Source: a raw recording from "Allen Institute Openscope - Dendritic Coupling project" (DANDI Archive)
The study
Awake, head-fixed mice, free to run on a wheel, view Gabor-patch sequences or natural movies whose patterns are violated in later sessions. The project asks whether coupling between apical dendrites and cell bodies of pyramidal neurons depends on how well visual input matches predictions; theories disagree.

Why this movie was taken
It is one of many recordings, an excerpt not chosen for its content and possibly uneventful, with no pattern violations. Male mouse 660986 (Rbp4-Cre;Camk2a-tTA;Ai93, 77 days), primary visual cortex. Layer 5 pyramidal neurons express GCaMP6f (brighter when calcium rises with activity). Two-photon planes recorded together: left, nominal 17 µm, aimed at apical dendrites; right, nominal 363 µm, aimed at cell bodies. A bright cell can ghost at the same spot in the other panel. Blank screen 0 to 9.8 s; then Gabor sequences to the end (four 0.3 s images, 0.3 s blank, every 1.5 s). Mean running speed is 0 until about 10.5 s, 2 to 9 cm/s until about 32 s, then 0 to 1. 160 frames, about 0.27 s each, 42.55 s in all; three raw frames averaged per frame, so brief events are blurred. Motion-corrected and denoised by the authors; fixed contrast set separately per panel; gamma 0.7. Scale not recorded; picture may be rotated or mirrored.

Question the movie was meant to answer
Does fluorescence change in either plane, where and when, and does any change relate to the visual stimulus, running or the other plane?

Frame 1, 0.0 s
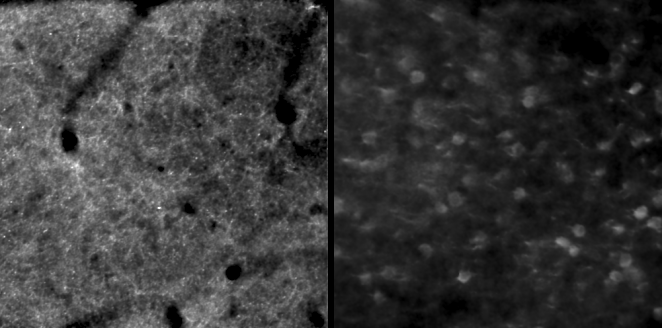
Layer 5 pyramidal neurons are seen here at their two ends. Their cell bodies lie in the deep plane as scattered, modestly bright discs, and their apical tufts fill the superficial plane, where fine processes from many cells interweave so densely that few can be followed. The unlabelled gaps in the tuft plane are probably blood vessels: elongated dark channels run to round openings, as where surface vessels dive into cortex.

Each neuron normally combines feedforward input arriving mainly on its basal and perisomatic dendrites with feedback and modulatory input onto its tuft. Action potentials can propagate back up the apical trunk, and in other preparations tuft calcium spikes can drive bursts at the soma. The larger project asks whether this coupling depends on how predictable the visual input is; this excerpt can show only activity to a blank screen, then unviolated sequences, with a bout of running.

The mouse is now still before a blank screen. GCaMP6f outlines many somata and a fairly even tuft neuropil with some bright puncta, but a single frame cannot separate calcium from indicator expression, so the brighter cells and puncta are not necessarily active. No tuft can be assigned to a particular soma; this frame serves as the resting reference.

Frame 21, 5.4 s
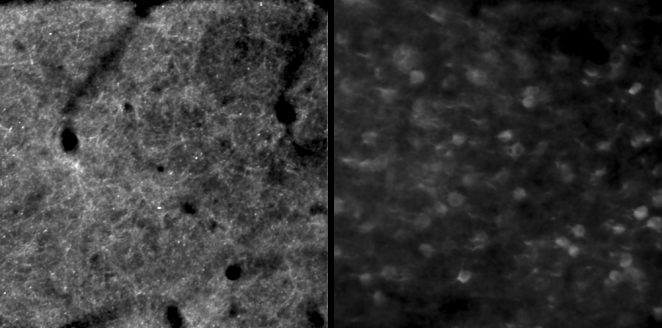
Individual layer 5 neurons fire spontaneously and sparsely while the mouse sits still before a blank screen, so neither a patterned stimulus nor running is needed to drive them. A soma near the middle of the deep plane bursts twice, peaking at 1.1 s and more strongly at 4.5 s, and has mostly faded by 5.4 s. Another toward the left, next to a horizontal process, brightens at 2.7 s and is back to baseline by 3.5 s. Such quick decay fits GCaMP6f reporting short spike bursts, although spikes cannot be counted here. Most somata keep a steady glow, which probably reflects resting indicator more than firing.

In the tuft plane, one process right of the left long vessel lights up weakly at 0.8 s, among other short segments, and strongly at 3.7 to 4.0 s. Both episodes fall about 0.3 to 0.5 s before the middle soma's peaks. They could share a neuron or an input, but two coincidences cannot show this, and the second time the branch peaks before the soma rises, unlike simple back-propagation. The left soma has no clear tuft partner. Its tuft may lie elsewhere, and about 40% of somatic events fade on the way to the tuft in other V1 layer 5 cells [PMC6974354].

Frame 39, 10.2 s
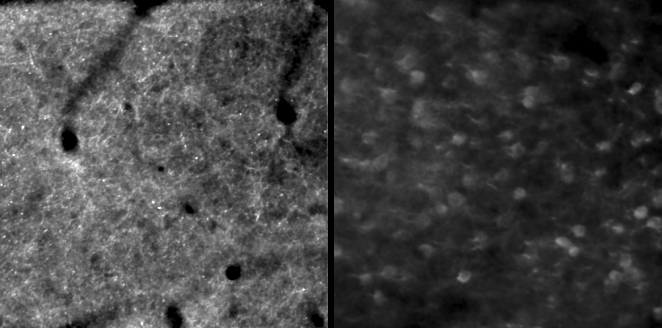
Activity stays local while the screen is blank, then a diffuse signal rises in both planes just after the Gabors appear. A soma at the upper margin of the deep plane flares at 6.4 s, as a thin tuft segment beside the right vessel also lights up; nothing ties the two to one cell. At 8.8 to 9.1 s several separate dendrites light up together, the clearest a bent one between the two long surface vessels, and all are gone by about 9.6 s. No soma flares with them. In other V1 layer 5 neurons nearly all tuft events also appear at the soma [PMC6974354], so the parent cells probably lie outside the deep plane, though local dendritic spikes remain possible.

By 10.2 s, about 0.4 s after Gabor onset, the tuft neuropil is roughly a quarter to a third brighter on the displayed scale, and the deep plane's background rises by a similar fraction. The rise precedes the first recorded running, so visual input is a good candidate, with arousal before the run as the alternative. A vessel opening near the centre narrows, so a small depth shift may contribute, but it would hardly brighten two separate planes so evenly.

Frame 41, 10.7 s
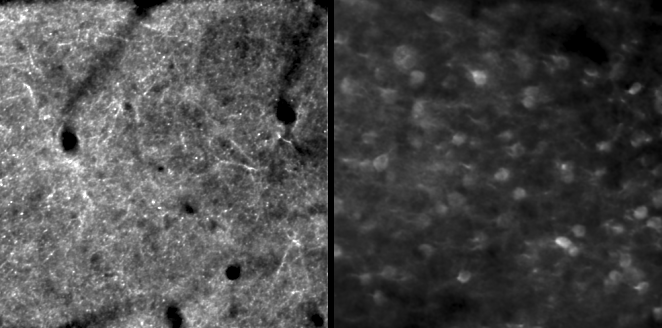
Layer 5 activity now rises in both compartments at once, and on two scales. The diffuse neuropil signal keeps climbing in both planes to about half above its blank-screen level on the displayed scale by 10.7 s. The increase is larger where labelling is brighter, so stray screen light adding equally everywhere is unlikely; it probably sums calcium in many unresolved processes.

On top of this, scattered tuft branches light up as continuous segments: a curved process left of the long vessel, a branched one near the small vessel opening, a long oblique branch in the right half and a forked one below it. Most appear between 10.4 and 10.7 s. Extended, separate segments suggest calcium rising along the branches of particular cells, by back-propagating spikes or dendritic spikes. In the deep plane, a soma in the upper middle brightens from 10.4 s, and one toward the lower right flares by 10.7 s. A depth change may also bring some branches and somata into view.

Running starts at about 10.5 s, during the first Gabor sequence, so visual drive and locomotor arousal cannot be separated here. Simultaneity fits soma–tuft coupling, but shared input would look the same because no branch is traced to a soma.

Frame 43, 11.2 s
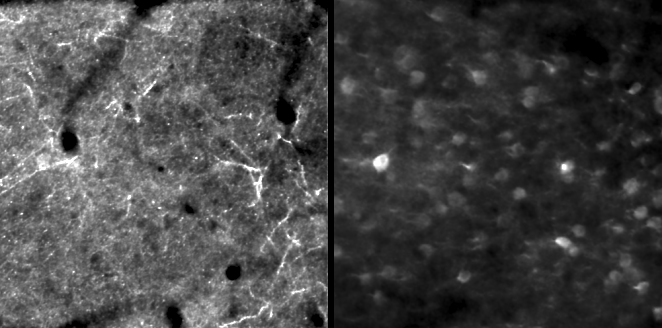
Layer 5 recruitment intensifies in both compartments soon after running begins. A soma at the left of the deep plane flares within one frame by 11.0 s and stays bright at 11.2 s; it lies just beside the cell that was active at 2.7 s, at the other end of the same curved process, but is a different neuron. A soma right of centre also rises, and the lower-right cell remains active, but the upper-middle one dims, so the population is not rising uniformly.

In the tufts, calcium rises along whole connected branches, including both arms of the fork below the oblique branch's end. The lower-right forked dendrite peaks at 11.0 s and is already fading, while a long process left of the round vessel strengthens through 11.2 s. Such staggered timing suggests separate neurons rather than one global signal. Back-propagating bursts or dendritic spikes could produce it, and the branches cannot be assigned to the active somata. A diffuse patch beside the left vessel matches the flaring soma's position and time course, so it is probably its ghost.

The rise falls around the fourth Gabor image and following blank, so stimulus and running remain confounded.

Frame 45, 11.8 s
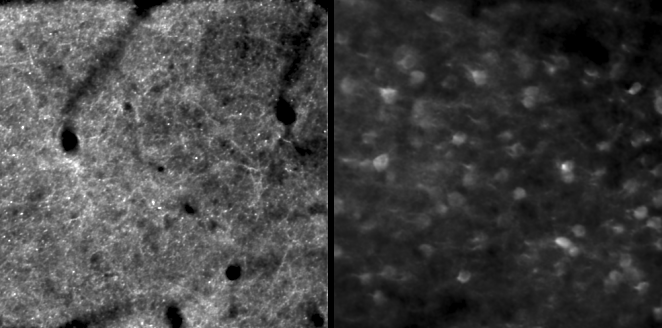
The tuft calcium event ends quickly, while the cell bodies follow their own time courses. By 11.5 s nearly all the lit branches have dimmed sharply, and by 11.8 s only faint traces of the central fork and the lower-right dendrite remain. The dimming branches keep their shape, so calcium clearance is a better explanation than a focus change. Calcium signals rise and decay faster in dendrites than in somata in other V1 layer 5 neurons [PMC6974354], as expected from their higher surface-to-volume ratio.

The left soma declines more gradually, and the diffuse patch at its matching position fades too, supporting the ghost reading. The lower-right soma stays fairly bright, while a different soma in the upper left rises through 11.5 and 11.8 s without an identifiable tuft response. Slower somatic decay could reflect larger volume or continued spiking.

The diffuse neuropil signal dips in both planes to a low at 11.5 s, as the second sequence's first Gabor is shown, and is turning up again by 11.8 s, though the tuft branches have not recurred. Running continues through the dip, so running alone does not set this rise and fall; a stimulus-paced component is possible, but one cycle cannot decide.

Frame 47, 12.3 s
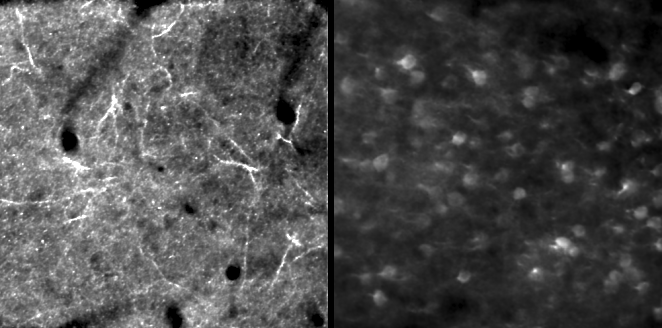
The tufts enter a second round of branch-wide calcium activity, so the first was not a single transient at running onset. At 12.0 s calcium is already up in processes below the left vessel opening and beside the small opening; by 12.3 s connected branches are lit across most of the plane. The central fork and lower-right dendrite light up again, so some of the same dendrites are re-recruited. The diffuse neuropil signal climbs in step in both planes, again to about half above its blank-screen level.

The somata again differ. A cell in the upper left, distinct from the one rising at 11.8 s, flares by 12.0 s, and others in the lower right and at the right join by 12.3 s. The left soma keeps dimming while the area beside the left vessel brightens again, so this second signal is at least partly dendritic, although the patch seen there at 11.0 s followed that soma as a ghost would.

Both rounds build around the third and fourth Gabor images, one sequence apart, which favours a stimulus-paced drive, but continued running could also sustain recurrent bursts. Back-propagating spikes and dendritic spikes remain indistinguishable.

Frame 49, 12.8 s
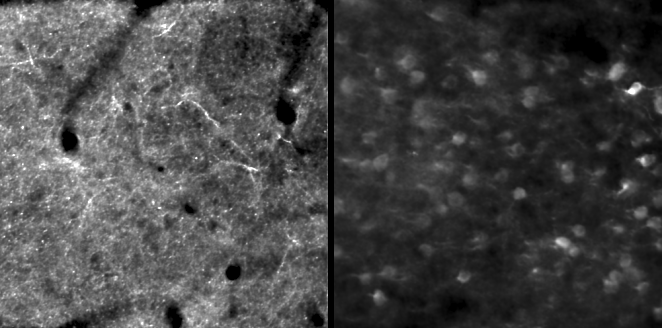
The second tuft round collapses while some cell bodies are still gaining calcium, so the two compartments part in time again. The process running left from below the left vessel opening has faded by 12.6 s. The central fork, the lower-right dendrite and the branches near the right vessel hold until then, and dim sharply by 12.8 s. One oblique branch above the fork instead becomes brighter and more continuous at 12.8 s, so not every dendrite follows the same time course.

At the right of the deep plane, one soma climbs through all three frames, with calcium also outlining its neurites. Its larger neighbour peaks at 12.6 s, and a cell below them keeps rising through 12.8 s, while the upper-left soma fades. Sustained or later spiking probably drives these rises, with no identifiable tuft partner.

The tufts again dim around the blank after the fourth Gabor. Two similar cycles suggest stimulus locking, but running continues and bursts could recur by chance.

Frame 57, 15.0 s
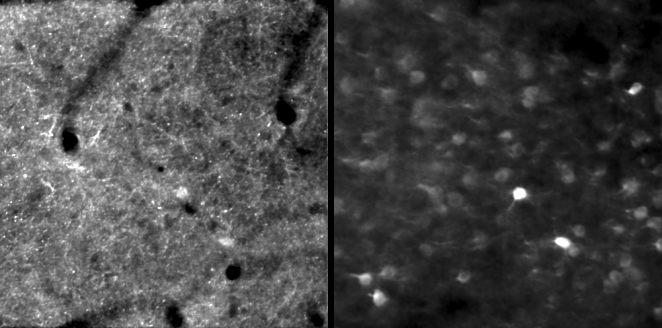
Layer 5 activity passes to other neurons. By 13.1 s the second tuft round has mostly faded, leaving the oblique branch. By 13.6 s a smaller set of dendrites lights up: long branches around the right vessel and processes left of and below the left vessel. They peak at 13.9 s and dim between 14.2 and 14.7 s; the central fork shows no clear return.

The middle and lower-right somata flare together by 13.6 s and stay bright to 15.0 s, when the middle cell rises further and calcium outlines a neurite. Repeated spiking probably sustains them. Compact tuft-plane patches at their matching positions are probably ghosts, not dendritic activity. A left-of-centre cell peaks briefly at 13.9 s. At 14.2 s the cell beside the horizontal process that was active at 2.7 s fires again, while its neighbour that burst at 11.0 s stays quiet. Two lower-left somata are bright by 15.0 s as new segments appear beside the left vessel.

Tuft activity peaks in the fourth Gabor, as in the preceding sequences, strengthening the case for stimulus timing, but the changing membership and ongoing running leave the cause of each event open.

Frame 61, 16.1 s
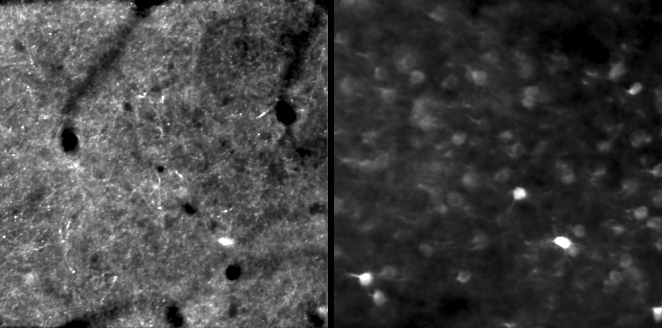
Different layer 5 neurons take brief turns in the tufts, while a few cell bodies stay loaded with calcium. The segments beside the left vessel fade after 15.0 s as branches around the right vessel light up at 15.3 s, peak together at 15.5 s and dim through 15.8 to 16.1 s. Their shared time course fits one cell or a few co-active cells, driven by back-propagating or dendritic spikes. By 16.1 s separate segments appear left of that vessel and near the small opening.

The middle soma finally dims, while the lower-right one stays very bright, probably through continued spiking. Of the lower-left pair, one brightens as the other declines, and a soma at the lower-right edge rises from 15.8 s. Tuft-plane patches track the middle and lower-right somata, supporting the ghost reading.

The 15.5 s peak falls near the fourth Gabor's end, but the 16.1 s activity comes early in the next sequence, so stimulus locking is not consistent across dendrites. Running continues.

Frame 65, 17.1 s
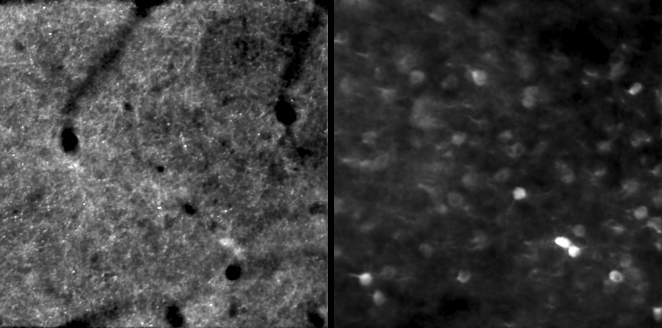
The tufts finish a brief, synchronous calcium event and go quiet, while a new set of cell bodies becomes active. Segments left of the right vessel, near the small opening and at the lower left strengthen together into connected branches at 16.3 s, then nearly all collapse by 16.6 s with vessel openings unchanged. One cell or a few co-firing cells could produce this, through back-propagating bursts or dendritic spikes. A soma at the right edge also peaks near 16.3 s, but nothing links it to these branches.

The upper-middle soma rises at 16.6 s; the lower-right cell's neighbour and another cell farther right climb from 16.9 s, without an obvious tuft partner. A second tuft-plane patch appears at the neighbour's position, strengthening the ghost reading. The first patch dims, so calcium in the lower-right soma is probably falling although its display is near saturation.

This tuft peak falls in the second Gabor and activity is low through the third and fourth, weakening a fixed stimulus phase. Running continues.

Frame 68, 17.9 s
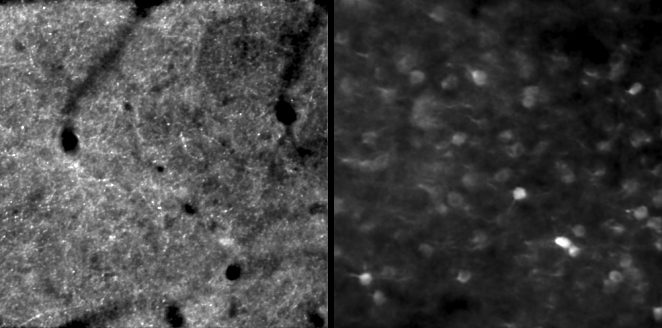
The cell bodies that fired last are now clearing calcium, while the neuropil and a small number of tuft dendrites start a new, modest rise. The lower-right soma's neighbour and the cell farther right both dim steadily from 17.4 to 17.9 s, as expected if their bursts have ended. The tuft-plane patch at the neighbour's position fades in step, further supporting the ghost reading. The lower-right and middle somata stay bright.

The tufts are almost quiet at 17.4 s, at the start of a sequence, with only faint segments below and right of the small opening. By 17.7 s a long process at the lower-left edge is lit, and by 17.9 s short segments run below and to the right of the left vessel opening. The edge process is already weaker at 17.9 s, so these probably belong to different neurons or respond to different local input.

The diffuse neuropil signal climbs in both planes from a low near sequence onset through the second and third Gabors, as in the first sequences. The mouse is running throughout, so this rise comes without a change from rest to running and fits a sequence-paced component better than a running one.

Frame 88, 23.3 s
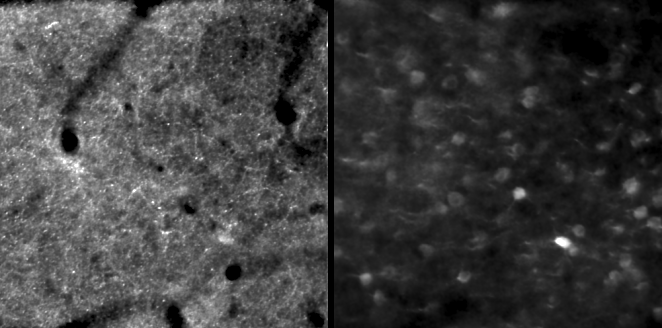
Layer 5 dendrites return to brief, branch-wide calcium events while different cell bodies take turns bursting. Scattered segments light up at 19.3 s; at 19.8 s a long oblique branch, a short process at its end and a forked dendrite below are lit, and all are gone by 20.6 s. At 21.4 to 21.7 s a connected arbor beside the right vessel lights up strongly and collapses by 21.9 s. A curved branch farther below that vessel follows at 23.0 s. Dendritic spikes or back-propagating bursts in one or a few neurons could explain each event.

In the deep plane, a soma at the right peaks at 18.5 s, a left-of-centre soma and the lower-left one are bright at 18.7 s, and the middle cell peaks near 19.8 s. Two upper cells flare at 20.9 s. The lower-right cell dims, then brightens again by 21.4 s, so it fires anew, and its tuft-plane patch follows, as a ghost should. A curved deep process, probably a dendrite, is also lit at 21.4 s, but nothing ties it to the arbor.

The 19.8, 21.4 and 23.0 s events all fall in or at the end of the fourth Gabor, supporting a stimulus-timed component, although the 19.3 s activity comes in the second and running continues.

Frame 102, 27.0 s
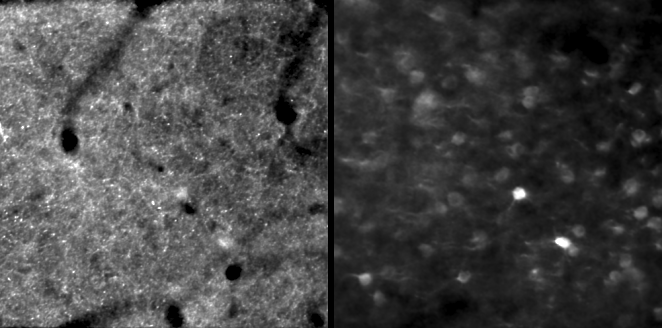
Two layer 5 neurons renew their firing at separate times, and a short multi-branch event crosses the tufts between them. The middle soma loses calcium until 25.2 s, then rises from 25.4 s and flares by 25.7 s with a neurite outlined, staying bright to 27.0 s, probably because bursting continues. The lower-right soma also declines, to a low at about 25.4 to 25.7 s, and rises again by 26.0 s. A patch at each cell's matching position in the tuft plane follows it, so these are probably ghosts. A soma toward the right edge and one in the upper middle peak together at 26.0 s, and the lower-left soma rises by 27.0 s.

In the tufts, short segments light up toward the lower left, left edge and upper right at 24.6 s, and others at 25.2 s. At 26.0 s longer processes light up together beside the small vessel opening and in the upper right half, and all but traces are gone by 26.5 s. An edge process is lit at 25.7 and 27.0 s.

The 26.0 s tuft event and the somata that peak with it fall at the end of the fourth Gabor, though the middle soma starts earlier, in the third. Running continues throughout.

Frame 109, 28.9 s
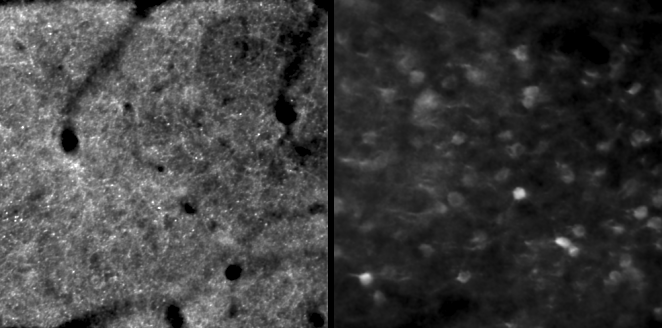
Separate groups of layer 5 neurons and dendrites fire briefly in succession, while cells that burst earlier clear their calcium. In the tufts, branches along the upper margin, beside the right vessel and near the small opening light up at 27.3 s. They remain lit at 27.6 s with processes at the lower left, then nearly all fade by 27.8 s. A separate upper-left group is lit at 28.4 and 28.6 s and gone by 28.9 s. Such quick collapse fits short dendritic spikes or back-propagating bursts.

The middle soma peaks near 27.3 s, then declines, and its tuft-plane patch fades with it, as a ghost should. The lower-left soma and the lower-right cell's neighbour peak around 27.6 to 27.8 s. One cell of an upper pair flares by 28.4 s, and a soma above it peaks at 28.6 s. The curved deep neurite left of the middle soma, already active at 21.4 s, rises from 28.1 s and is brightest at 28.4 s, with no matching somatic flare, so its parent may lie out of plane.

The first tuft event spans the fourth Gabor and blank, like most larger ones so far, but the second comes around the third, so individual groups vary in timing about any common stimulus phase. Running continues.

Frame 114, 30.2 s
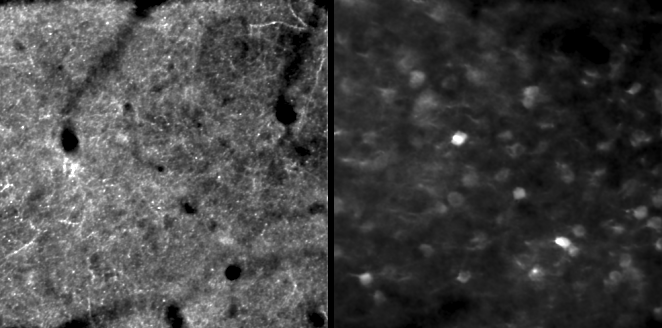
One layer 5 neuron bursts strongly, and the tufts are recruited broadly only after its soma has begun to dim. A soma left of centre in the deep plane flares by 29.4 s, is brightest at 29.7 to 30.0 s and eases by 30.2 s, probably after a short train of spikes. The lower-right soma also regains calcium at 29.4 s, then declines. A compact tuft-plane patch follows each cell, as ghosts would.

In the tufts, short segments at the left edge and upper right light up at 29.4 s and mostly fade by 29.7 s. At 30.2 s, branches appear together in the upper-right corner, along the right vessel and toward the lower left, probably from several neurons. Calcium also rises below the left vessel opening with no bright soma at the matching position, so this is dendritic. A small bright deep spot with fine processes, perhaps a dendrite or the edge of a soma, joins them.

The soma rises around the first Gabor and the tufts around the third to fourth, during continued running.

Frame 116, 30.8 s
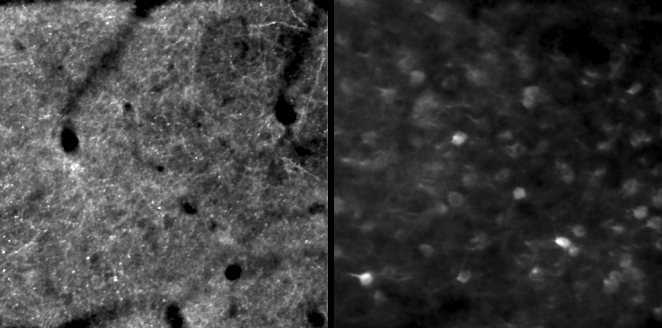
The tufts end their broad recruitment together, and only afterwards does a different cell body burst. Calcium holds in branches along the right vessel, below the left vessel opening and toward the lower left until 30.5 s, when short segments beside the small opening and left of the long vessel also strengthen. Nearly all collapse by 30.8 s with vessel openings unchanged, as expected when brief dendritic spikes or back-propagating bursts stop. One oblique process below the right vessel becomes clearer as the others fade, so it probably belongs to another neuron.

The lower-left soma flares within one frame at 30.8 s, with calcium outlining a neurite, probably after a fresh burst. The left-of-centre soma keeps dimming and its ghost patch disappears. The small deep spot with fine processes fades alongside the tufts; that timing alone does not link them.

The tufts again peak around the fourth Gabor and dim through the blank, while the soma rises near the next sequence's onset. Running continues, so the drivers remain confounded.

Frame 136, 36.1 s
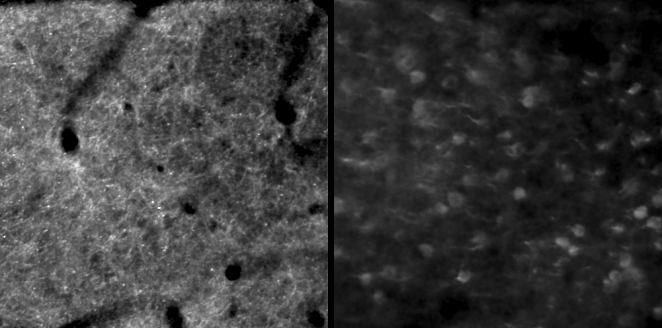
Layer 5 activity thins out as the run ends at about 32 s, although the Gabor sequences continue. At 31.6 s, during the third Gabor and late in the run, clustered puncta and short segments between the two long vessels light up; an upper-left soma peaks at 31.3 s, and both have faded by 32.6 s. The lower-left soma clears its calcium gradually to a dim disc by 34.3 s, and the lower-right soma also declines, probably because their bursts have stopped.

Rest does not silence the network. The middle soma flares from 32.9 s, peaks at 33.2 s with its ghost patch in the tuft plane, and decays through 35.3 s. A curved deep neurite lights separately at 33.7 s and is fading by 34.3 s. At 35.1 s, in the blank after a fourth Gabor, a long process by the lower round vessel and short segments elsewhere light up; they are gone by 36.1 s. The diffuse neuropil of both planes rises and falls again with the sequence, peaking near 33.2 s, so this modulation does not depend on running.

Sparser firing fits lower arousal, since locomotion raises visual responses of V1 pyramidal neurons in other studies [PMC5030095], but adaptation could contribute.

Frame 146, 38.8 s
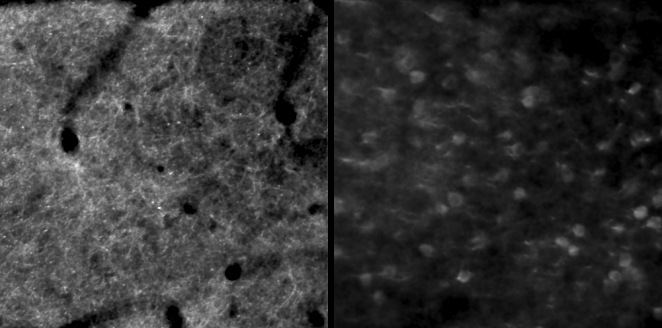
Layer 5 neurons are mostly quiet at rest, but one brief episode activates a few tufts and cell bodies together. At 36.9 s, early in a sequence's first Gabor, only a short tuft segment near the top of the left long vessel lights up. By 37.5 s, around the third image, calcium is up in a process beside the small vessel opening, in thin segments farther down and to the right, and in a spot toward the lower right. A large upper-left soma and a small cell or neurite at the right edge of the deep plane are also bright, and all have faded by about 38.0 s, as expected after short bursts. Another soma near the right edge and one near the middle rise only as the tufts fade, at 37.7 to 38.0 s.

This coincidence fits back-propagating spikes or shared input, but no branch is traced to a deep structure. The middle soma keeps clearing calcium, and the tufts stay quiet through 38.8 s, into the next sequence. With almost no movement, running is not needed for joint activity; one episode cannot establish a visual response.

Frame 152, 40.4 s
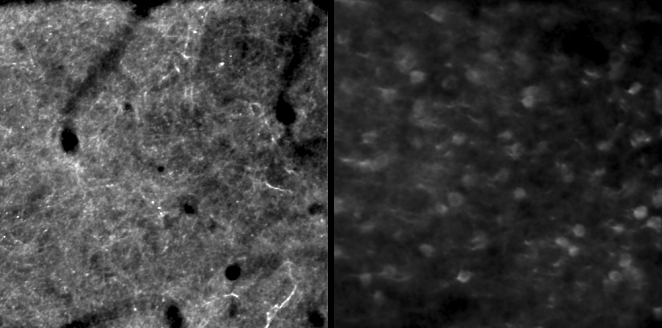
Layer 5 activity stays sparse at rest, then the tufts mount a wider calcium event without a matching burst among the visible cell bodies. At 39.1 s, around the third Gabor, two short segments in the right half and a process by the small vessel opening light up; they fade over the next half second. The left soma then flares beside its horizontal process at 39.3 s, peaks by 39.6 s and is near baseline by 40.1 s, probably after a short spike burst. The two are not demonstrably linked.

In the next sequence, small segments below the right vessel light up by 40.1 s. By 40.4 s, around the second to third Gabors, calcium is up along the lower-right dendrite, an oblique process below that vessel and several upper branches, with vessel openings unchanged. Dendritic spikes or back-propagation from out-of-plane somata could explain this. Running is not needed for multi-branch recruitment, though a visual cause remains unproven.

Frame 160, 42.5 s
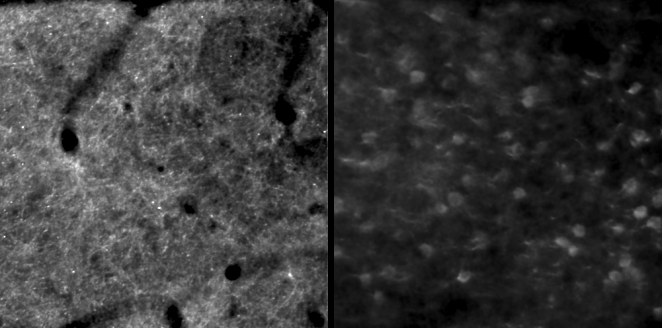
The tufts end their multi-branch event quickly, and the next Gabor sequence does not evoke another. At 40.7 s, around the third to fourth images, calcium is still up in the lower-right dendrite and the oblique process below the right vessel, and upper segments strengthen. At 40.9 s segments near the small openings and below the left vessel opening remain, and a deep process or cell left of the middle brightens briefly. Nearly all are dark by 41.2 s, as expected after brief dendritic spikes or back-propagating bursts.

During the next sequence only small local signals appear: a thin oblique segment near the middle at 41.7 s, a few puncta beside the left long vessel at 42.3 s, and, at 42.5 s, a compact spot with fine processes near the upper end of the lower-right dendrite, perhaps a branch point. In the deep plane, a soma near the right edge brightens by 42.3 s and stays up, with no matching broad tuft event.

Successive regular sequences at rest thus recruit different branches. They need not be the same images: in a closely related version of this stimulus the mean orientation changes between sequences [PMC10860604]. Visual drive may therefore contribute even though individual branches are not reliably locked, and soma–tuft coupling is not established here.

